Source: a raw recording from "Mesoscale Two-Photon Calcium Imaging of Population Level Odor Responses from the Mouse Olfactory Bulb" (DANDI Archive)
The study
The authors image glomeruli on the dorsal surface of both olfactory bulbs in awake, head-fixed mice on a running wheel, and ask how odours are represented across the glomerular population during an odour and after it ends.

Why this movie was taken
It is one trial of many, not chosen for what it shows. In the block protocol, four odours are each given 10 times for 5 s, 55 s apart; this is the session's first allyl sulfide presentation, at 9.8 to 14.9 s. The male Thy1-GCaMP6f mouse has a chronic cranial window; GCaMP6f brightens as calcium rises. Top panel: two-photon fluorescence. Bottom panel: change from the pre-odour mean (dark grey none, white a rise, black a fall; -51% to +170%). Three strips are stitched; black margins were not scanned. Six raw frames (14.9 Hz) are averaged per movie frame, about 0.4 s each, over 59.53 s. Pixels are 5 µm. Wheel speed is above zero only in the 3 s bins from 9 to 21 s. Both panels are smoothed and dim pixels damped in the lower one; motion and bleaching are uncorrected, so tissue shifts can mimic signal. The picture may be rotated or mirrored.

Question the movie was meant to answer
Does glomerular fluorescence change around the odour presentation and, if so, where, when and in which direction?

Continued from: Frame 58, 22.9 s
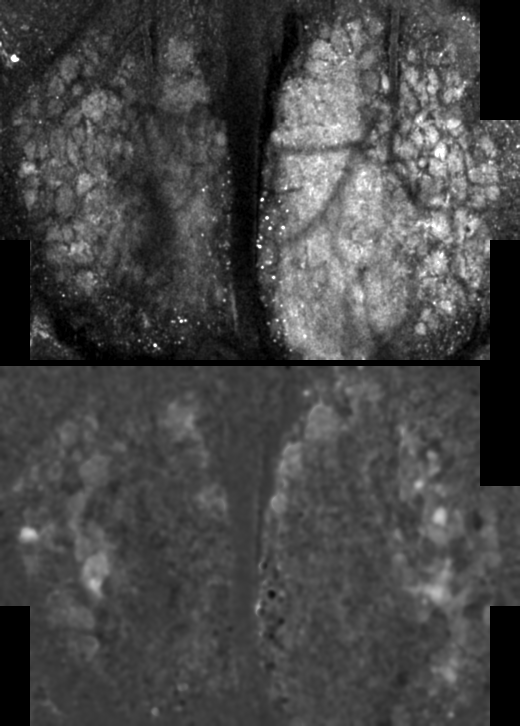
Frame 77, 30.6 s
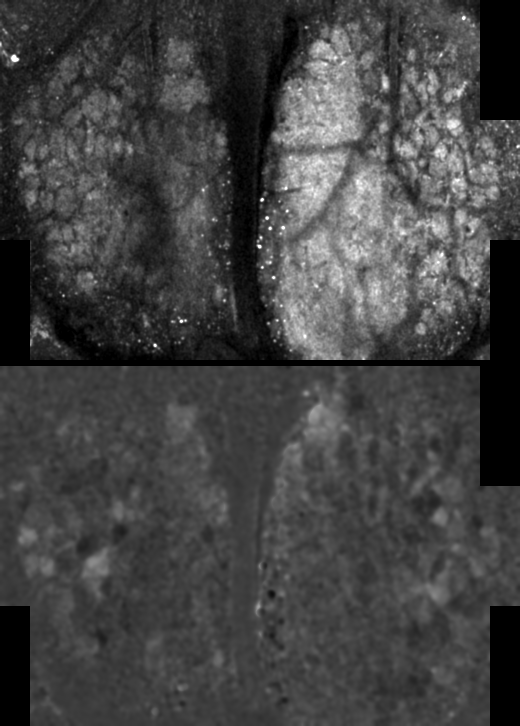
Glomeruli in both bulbs settle toward baseline, interrupted by one broad burst about 13 s after allyl sulfide ends, with the mouse no longer running. Excitation thins by 25.3 s, although one midline-facing glomerulus in the brighter bulb stands out. At 28.2 s lateral glomeruli rise together in both bulbs and the midline-side groups rebound, while a few sharply bounded neighbours go dark, consistent with local inhibition. The rise ebbs at 29.4 s and is mostly gone by 30.6 s. Like the pre-odour burst, it shows that coordinated excitation needs neither running nor the odour being delivered; sniffing or arousal is a probable driver.

Much of the sparse activity seen at 22.9 s decays slowly rather than stopping. The dimmer bulb's lateral patch and edge glomerulus and the brighter bulb's lateral cluster decline from about 70–120% to about 40–50% by 30.6 s. Such gradual fading at similar rates in both bulbs fits a slow odour after-response, or a lingering change of state. The compact glomerulus beside the brighter bulb's vessel is more variable: it flickers near 27 s, drops by 28.2 s and partly returns at 30.6 s, suggesting intermittent drive. Midline-rim spots remain displaced, so residual brightness there is uncertain.

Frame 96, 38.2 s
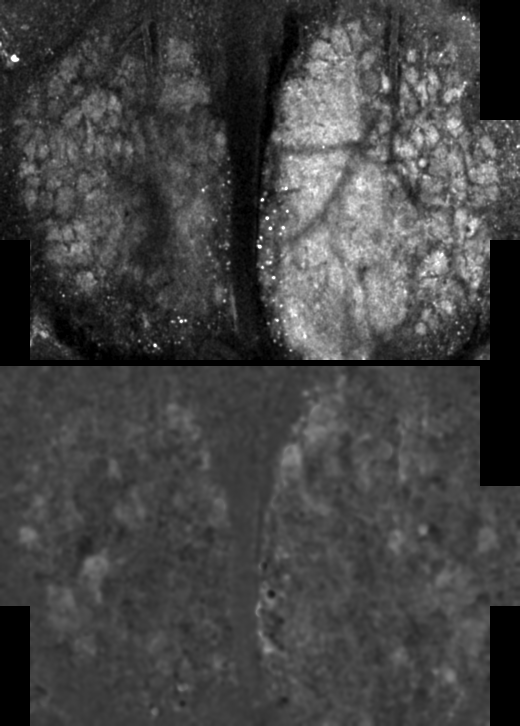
Glomeruli in both bulbs are mostly quiet by 38.2 s, about 23 s after allyl sulfide ends, but a matched lateral set first swings sharply up and then down. By 33.0 s several compact lateral glomeruli reach about 45–70% in each bulb, while the midline-side groups, still raised at 31.8 s, weaken. At 35.0 s the same glomeruli fall together to about 10–30% below baseline. They are the ones that dipped around odour onset, so neither their rises nor their dips require odour delivery. Shared spontaneous or breathing-related drive to glomeruli with similar tuning is probable, and a pause in tonic input explains synchronous dips in both bulbs at least as simply as inhibition.

Other activity fades unevenly: the brighter bulb's lateral cluster stays high at 34.6 s, wanes, partly rises again at 37.0 s and is weaker by 38.2 s. One glomerulus medial to the long vessel sinks below baseline at 35.8 and 37.0 s, then recovers, fitting transient inhibition or lost tonic input.

The dimmer bulb's lateral patch stays above the reference throughout, at about 25–50%. That bulb has returned to register sideways, so a lasting lateral shift is a poor explanation. A slowly decaying after-response or slow drift in spontaneous activity remains possible. Midline-rim spots in the brighter bulb are still displaced.

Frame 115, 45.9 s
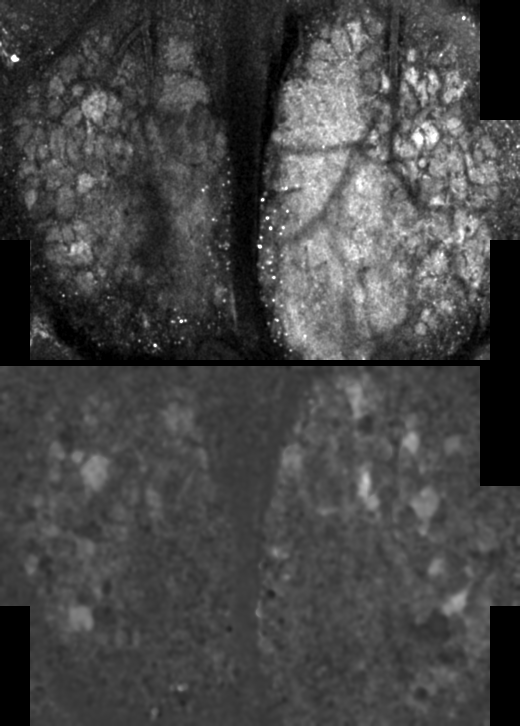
Glomeruli in both bulbs stay mostly near baseline for several seconds, then a selective set fires together about 31 s after allyl sulfide ends. A weaker rise spans many glomeruli of both bulbs at 43.9 s and is gone by 44.7 s. Otherwise scattered lateral glomeruli rise while neighbours in the brighter bulb's lateral field dip below baseline, consistent with local inhibition or loss of tonic drive.

By 45.9 s, compact whole glomeruli on both sides of the brighter bulb's long vessel and several lateral ones in the dimmer bulb brighten sharply, one medial to the vessel starting 0.4 s earlier, while the smooth central tissue stays flat. The strongest in each bulb include the lateral set that flared at 33.0 s and dipped at 35.0 s, so it recurs. A sniffing bout is a probable trigger. So late after the odour and without running, this burst is more likely spontaneous than an after-response.

The dimmer bulb's lateral patch fluctuates but keeps declining, to about 20–35% by 45.9 s, as does the brighter bulb's lateral cluster. With the dimmer bulb in sideways register throughout, slow decay of activity is likelier than a lasting lateral shift. The brighter bulb's midline-facing glomerulus fades after 40.6 s, then recovers at 45.9 s.

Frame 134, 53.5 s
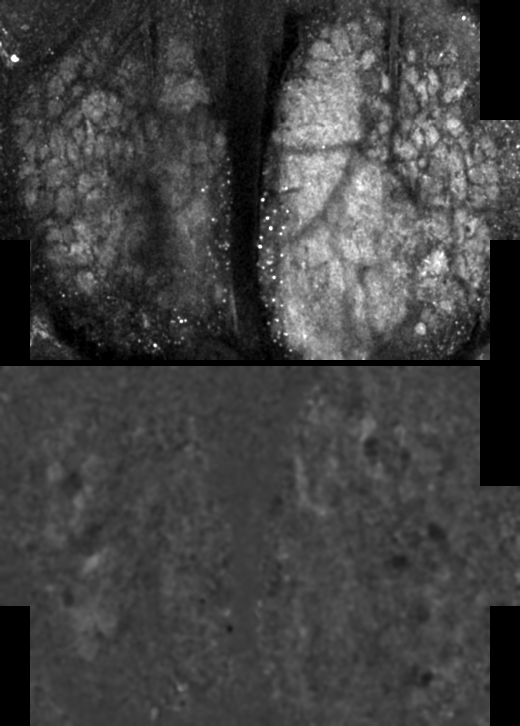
Glomeruli go through a fading selective burst, a broader weak rise and a second selective burst, all far too late to read simply as an odour response. After 45.9 s the first burst drains unevenly: the bright glomerulus medial to the brighter bulb's long vessel loses most of its signal by 47.1 s, while a large one lateral to the vessel and two in the dimmer bulb persist, then fade by 48.3 s. A diffuse rise follows, peaking near 49.5 s and reaching the midline-side groups and midline-facing glomeruli as well as lateral ones; calcium is near baseline again at 51.1 s. By 52.3 s many of the first burst's glomeruli rise again, joined by others, including an intense far-lateral one that had already flickered at 50.7–51.1 s. Shared sniff-driven input probably explains this, though arousal is possible.

By 53.5 s both bulbs are quiet. One glomerulus medial to the vessel goes from dark at 48.3 s to bright at 51.1 s to dark again, fitting intermittent drive and local inhibition. A thin arc along the smooth tissue's midline side persists through bursts and quiet alike, as it has on and off since about 33 s, so a slight lasting tissue shift is likelier there.

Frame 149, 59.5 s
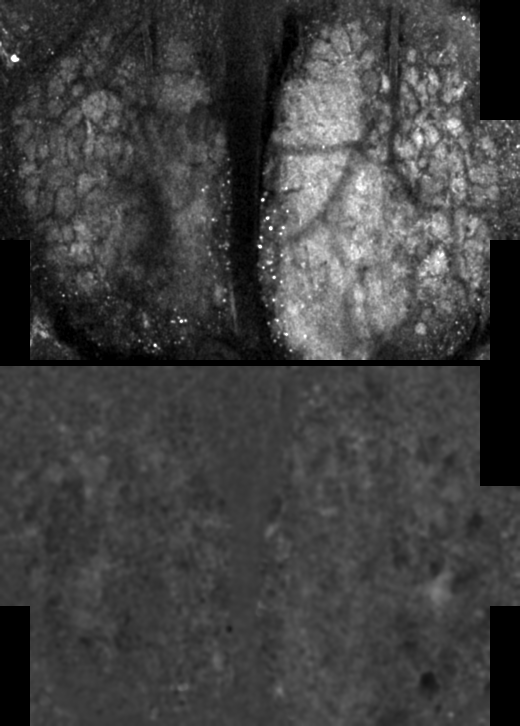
Glomeruli in both bulbs fire one last coordinated burst about 40 s after allyl sulfide ends, then return close to the pre-odour mean. They are quiet through 54.7 s; at 55.1 s the midline-side groups and many lateral glomeruli rise together in both bulbs, while a few sharply bounded neighbours go dark. The burst is already ebbing at 55.5 s. By 56.3 s the midline-side groups have fallen, but selected lateral glomeruli remain bright, chiefly in the dimmer bulb. Most fade by 57.5 s.

This broad-then-selective sequence resembles one seen during the odour, so it probably reflects sniff-driven input rather than odour coding. Because the midline-side groups join this burst as they joined the pre-odour one, their activity alone does not identify the odour. The few lateral glomeruli raised during allyl sulfide but silent in both bursts are more selective candidates, though one trial cannot prove it.

Some lateral areas are slightly low at 58.7 s, and part of the brighter bulb's lateral cluster brightens alone by 59.5 s, so the resting bulb is not silent. A small area at the far end of the brighter bulb's lateral field dips at 57.5 s and again near the end, through reduced activity or slight tissue displacement.

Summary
Each glomerulus gathers sensory axons expressing one receptor type onto mitral and tufted cell dendrites, while local interneurons can inhibit it. Here GCaMP6f reports mainly those output neurons. Both bulbs were near rest at 0 s, then shared a burst at 6.8 s, before any odour, that ended by 8.0 s. Allyl sulfide began at 9.8 s. After synchronous dips in a few lateral glomeruli, matching midline-side groups in the two bulbs rose from 10.5 s, and activity became widespread by 10.9 s. Excitation then waxed and waned while the midline-side groups and a few lateral glomeruli stayed raised. Surges followed the odour at 15.3 and 17.3 s, during running. Broad activity drained between 20.5 and 22.9 s as running ended, leaving some lateral areas that declined slowly over the next 20–30 s. Weaker coordinated rises recurred near 28, 33, 44, 46, 49.5, 52 and 55.1 s, and the bulbs finished close to baseline. Sniffing or arousal probably paced these bursts; in awake mice the bulb-wide output signal follows sniff timing [PMC3610170].

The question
Partly answered. Fluorescence clearly changes around the odour: mostly rises, within about 1 s of onset, in midline-side groups of both bulbs and many lateral glomeruli (10.5–14.1 s), with a few sharply bounded glomeruli at or below baseline (10.9–11.7 s). Activity continues after offset, surging at 15.3 and 17.3 s. A lateral patch in each bulb and one edge glomerulus stay raised well beyond indicator decay, near 40–50% at 30 s. The movie cannot establish the cause. A similar burst precedes the odour and also lifts the reference, running overlaps the odour and the surges, and later bursts need neither. The midline-side groups are strong during the odour but join non-odour bursts. More selective candidates are a few lateral glomeruli raised about 60–120% during the odour yet silent in the bursts at 6.8, 28.2 and 55.1 s; one cluster in the dimmer bulb falls as the odour ends while its neighbours surge. In a separate trial of this mouse, with methyl salicylate and no running, about 3% of the bulb tissue rose above 40% during the odour, against about 39% here, which suggests that much of the broad rise here is not simply odour coding. Tissue shifts, up to 8–9 µm at 16.1 s, make the midline rim unreliable.

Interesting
First, a small lateral set, two prominent glomeruli in each bulb, rises and falls almost in unison (trace correlations 0.93–0.97). It dips at odour onset (9.7–10.1 s), surges at 15.3, 17.3, 33.0 and 45.9 s, and dips again at 35.0 s without odour or running. Shared sensory drive to glomeruli of similar tuning, modulated by breathing, could explain this; a receptor's axons are known to converge on about two glomeruli per bulb [PMC2440537], but the movie cannot show receptor identity. I am confident of the synchrony, not its cause. Recording breathing while blocking one nostril would test it.

Second, matching lateral patches in the two bulbs and one edge glomerulus, near baseline before the odour, fade over tens of seconds (22.9–45.9 s). A slow odour after-response is possible, but running had only just stopped and slow depth drift is uncorrected. Confidence is moderate in the decay and low in its cause. Repeats without running, and blank-air trials, would separate these.

Third, coordinated bursts occur in both bulbs without odour delivery or running (6.8, 28.2, 55.1 s), and broad excitation is sometimes followed by selective lateral activity (11.3–11.7, 55.1–56.3 s). Sniffing or arousal could drive the bursts. Confidence is high in the bursts, moderate in the sequence and low on mechanism. Sniff-aligned repeats with pupil recording, then silencing periglomerular or short-axon cells, would test it.

